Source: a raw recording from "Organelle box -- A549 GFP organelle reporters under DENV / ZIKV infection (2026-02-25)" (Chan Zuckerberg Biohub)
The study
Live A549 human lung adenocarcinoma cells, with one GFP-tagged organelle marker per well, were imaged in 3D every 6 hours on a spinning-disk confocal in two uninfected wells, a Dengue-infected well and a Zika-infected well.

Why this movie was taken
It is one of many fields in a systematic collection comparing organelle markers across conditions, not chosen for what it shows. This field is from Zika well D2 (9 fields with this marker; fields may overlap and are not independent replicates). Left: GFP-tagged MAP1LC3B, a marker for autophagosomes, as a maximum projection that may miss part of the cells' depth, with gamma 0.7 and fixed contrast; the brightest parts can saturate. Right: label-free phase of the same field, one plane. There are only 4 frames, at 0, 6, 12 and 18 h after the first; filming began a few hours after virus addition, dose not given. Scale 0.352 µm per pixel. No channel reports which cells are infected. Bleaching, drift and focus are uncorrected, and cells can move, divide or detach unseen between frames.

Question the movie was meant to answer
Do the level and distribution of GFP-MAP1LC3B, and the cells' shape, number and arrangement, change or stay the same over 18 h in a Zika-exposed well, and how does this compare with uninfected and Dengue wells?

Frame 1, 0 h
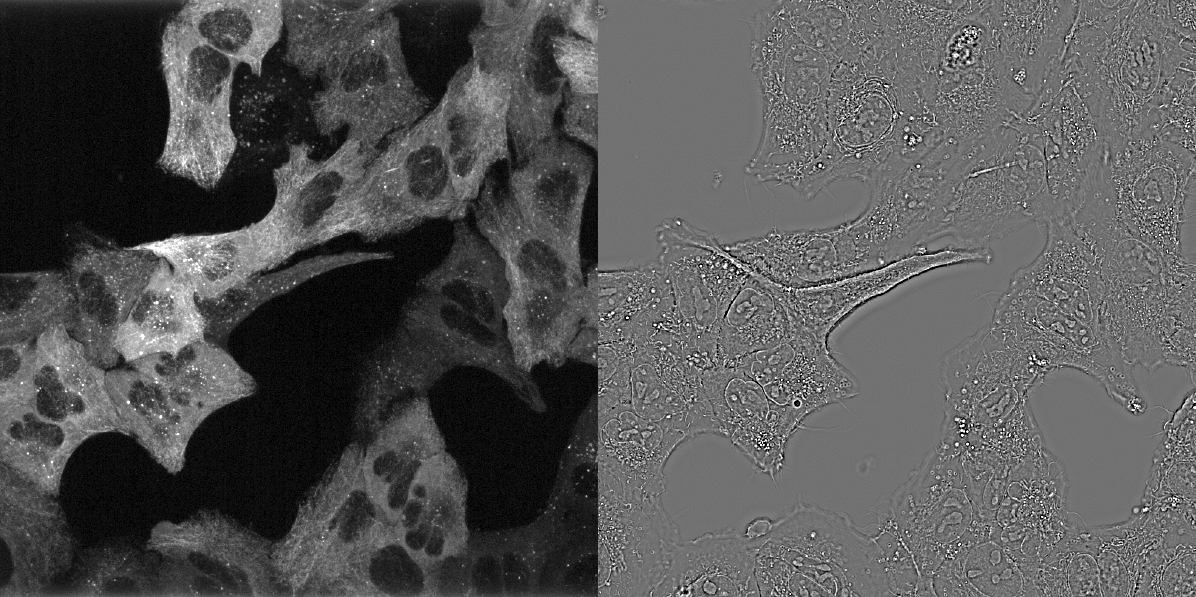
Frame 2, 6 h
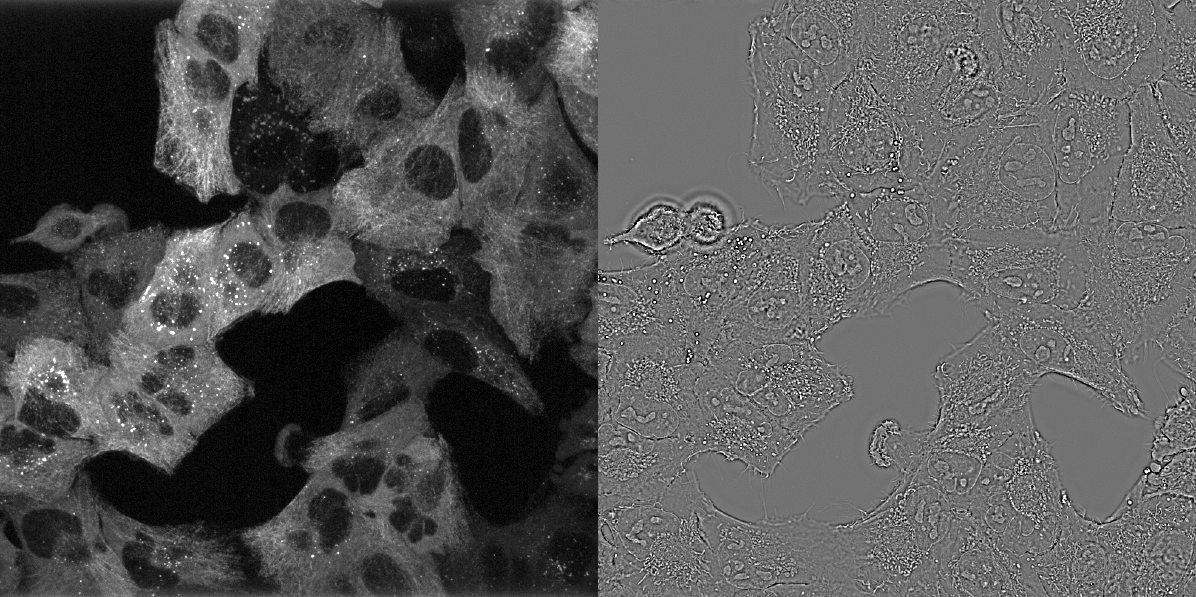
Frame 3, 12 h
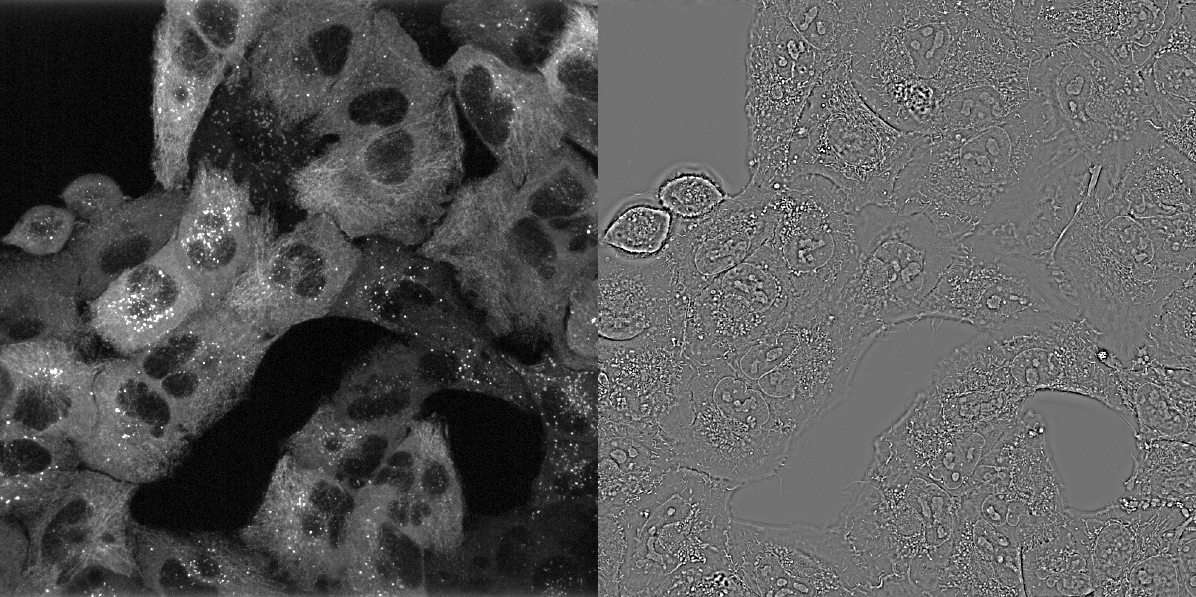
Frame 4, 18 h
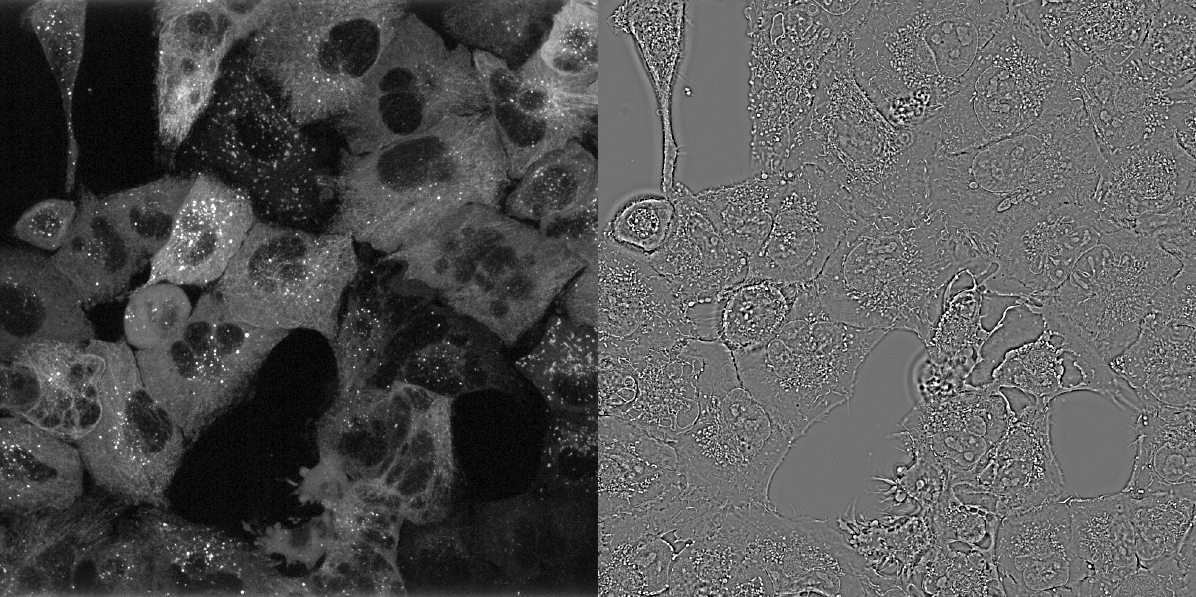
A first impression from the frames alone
The vacuole foam is enclosed by one continuous curved LC3B-bearing rim, as if it were a single body. Frames: the LC3-poor compartments are packed together and bounded on their outer side by a smooth, arched, LC3B-bright rim, with ordinary-looking cytoplasm outside it. Separate vacuoles swelling in the cytoplasm would not need a common boundary. Inference: three readings fit: (a) a vacuolated cell rounded onto or pressed into its neighbour; (b) a cell-in-cell (entotic) structure, whose enclosing vacuole is known to recruit LC3 without autophagosomes; (c) one large remodelled organelle domain, such as collapsed and swollen ER, that pushes cytoplasm into a rim. The notes treated it only as vacuoles within one cell. A maximum projection cannot separate these.

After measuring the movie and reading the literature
Rim around vacuoles is probably the cell's edge
In one cell of a Zika-exposed well that had filled with clear bubbles by 18 hours, the bright rim around them mostly lies where the cell already met its neighbour six hours earlier, so it is probably the cell's own edge and not a new body or a swallowed cell.

What could not be tested comes first. There is no z-stack, membrane or DNA stain, infection marker or LC3-lipidation control, and the finding is one cell in one frame. A maximum projection can stack overlapping layers into a line, so it could produce or exaggerate this rim.

The observation is partly right. At 18 h clear vacuoles crowd one side of a cell at the left image edge, and a bright arc of about 62 µm bounds them on the right and below. It is only modestly brighter than cytoplasm, 68-91 against about 69 units, and similar to some septa between vacuoles. It is weak on its upper-right stretch. A trace across the upper left found no rim, and the left side is cut off, so a complete enclosure was not seen.

The telling evidence is the previous frame. At 12 h, before the foam, this cell met its right-hand neighbour along a dark curved border. The 18 h rim follows that border with a mean offset of 2.7 px. In 400 random cell windows at each of three widths, only 1.5-2.8% of traced pairs lay as close. The cytoplasm outside the rim belongs to that neighbour, which has its own nucleus, and a dark gap lies outside the lower left.

Some measurements disagree. The upper-right hook lies about 2.5 µm beyond the old border, and there the trace followed an inner wall. Two ordinary edges measured in the same frame were not brighter than their interiors. Neither line is exceptional in strength on its own. Overlap onto the neighbour, or some LC3 on vacuole membranes, therefore remains possible.

I conclude that separate vacuoles probably swelled in one cell and pressed its margin into a bright line, about 80%. This favours the mildest of the reader's readings, with no positive sign of a swallowed cell or a single giant organelle.

Vacuolated cells appear in 3 of 3 other infected movies and 0 of 2 uninfected ones. A bright margin line appears by eye in 3 of the 6 vacuolated cells cropped, in 2 of 5 movies opened. This fits virus-associated vacuolisation without proving cause.

The record reports nothing on it. Zika-associated vacuolisation is known (the primary paper could not be opened), as is LC3 on entotic vacuoles after monensin. Nothing of substance is left as new.

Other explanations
(1) Cell partly overlapping its neighbour (reader's a): overlaps with the best explanation and probably contributes at the hook; included in the 80%.
(2) Entotic cell-in-cell (b), about 5%. For: the bulging hook and neighbouring cytoplasm outside. Against: no closure seen, gap outside the lower left, rim on the old border. Needs the z-stack; not excluded.
(3) One remodelled organelle domain in one cell (c), about 6%. Against: cytoplasm outside on the right belongs to another nucleated cell; separate vacuole outlines in phase. Needs an ER marker; not run.
(4) LC3 genuinely lipidated on the outermost vacuole membranes, about 8%. For: rim up to about 1.3 times cytoplasm. Against: septa similar, and projected soluble GFP in thin cytoplasm could look the same. Needs a lipidation-defective marker; not run.
(5) Pure display, saturation, drift or focus artefact, about 1%: phase shows parts of the same outline, saturation 0.12%, drift below 0.5 px.

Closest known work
Nearest opened: PMC9555206. ZIKV-infected human neural progenitors form cytoplasmic vacuoles (217 of 247 infected cells), and it cites ER-derived vacuolisation and paraptosis-like death. Same: vacuoles with Zika. Differs: cell type, electron microscopy, no GFP-LC3 margin. What is left as new: only a live GFP-LC3 picture of such a cell's edge, which is ordinary.
PMC6971992 (opened), review: ER-derived vacuoles in ZIKV infection. Same: vacuolisation. Differs: no live LC3, no rim.
PMC5813257 (opened): LC3 on entotic corpse vacuoles in monensin-treated cells, ATG16L1 WD40-dependent. Same: LC3 on a large enclosing vacuole. Differs: engulfed corpse and drug; here an arc along a cell border.
PMC5470047 (Monel 2017): attempted, not available; known only through PMC9555206 and PMC6971992.
PMC5710917 (abstract only): lectin-induced paraptosis-like vacuolation with LC3 puncta.

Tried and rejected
Compartments as nuclear lobes: GFP level could not decide; phase texture argued against.
Row-by-row border registration: too noisy (SD 5.4 px); replaced by minimum-cost paths.
Uniform-random null in a check: too crude; replaced by 400 random windows at each of three widths.
Ordinary-edge brightness control: two traces, neither brighter than its interior, so rim brightness is not explained by edges alone.
'No vacuolated cell in ZIKV_6': withdrawn after phase crops showed vacuoles in two cells.
Round body at the left image edge: probably a nucleus, unresolved because it is cut off.

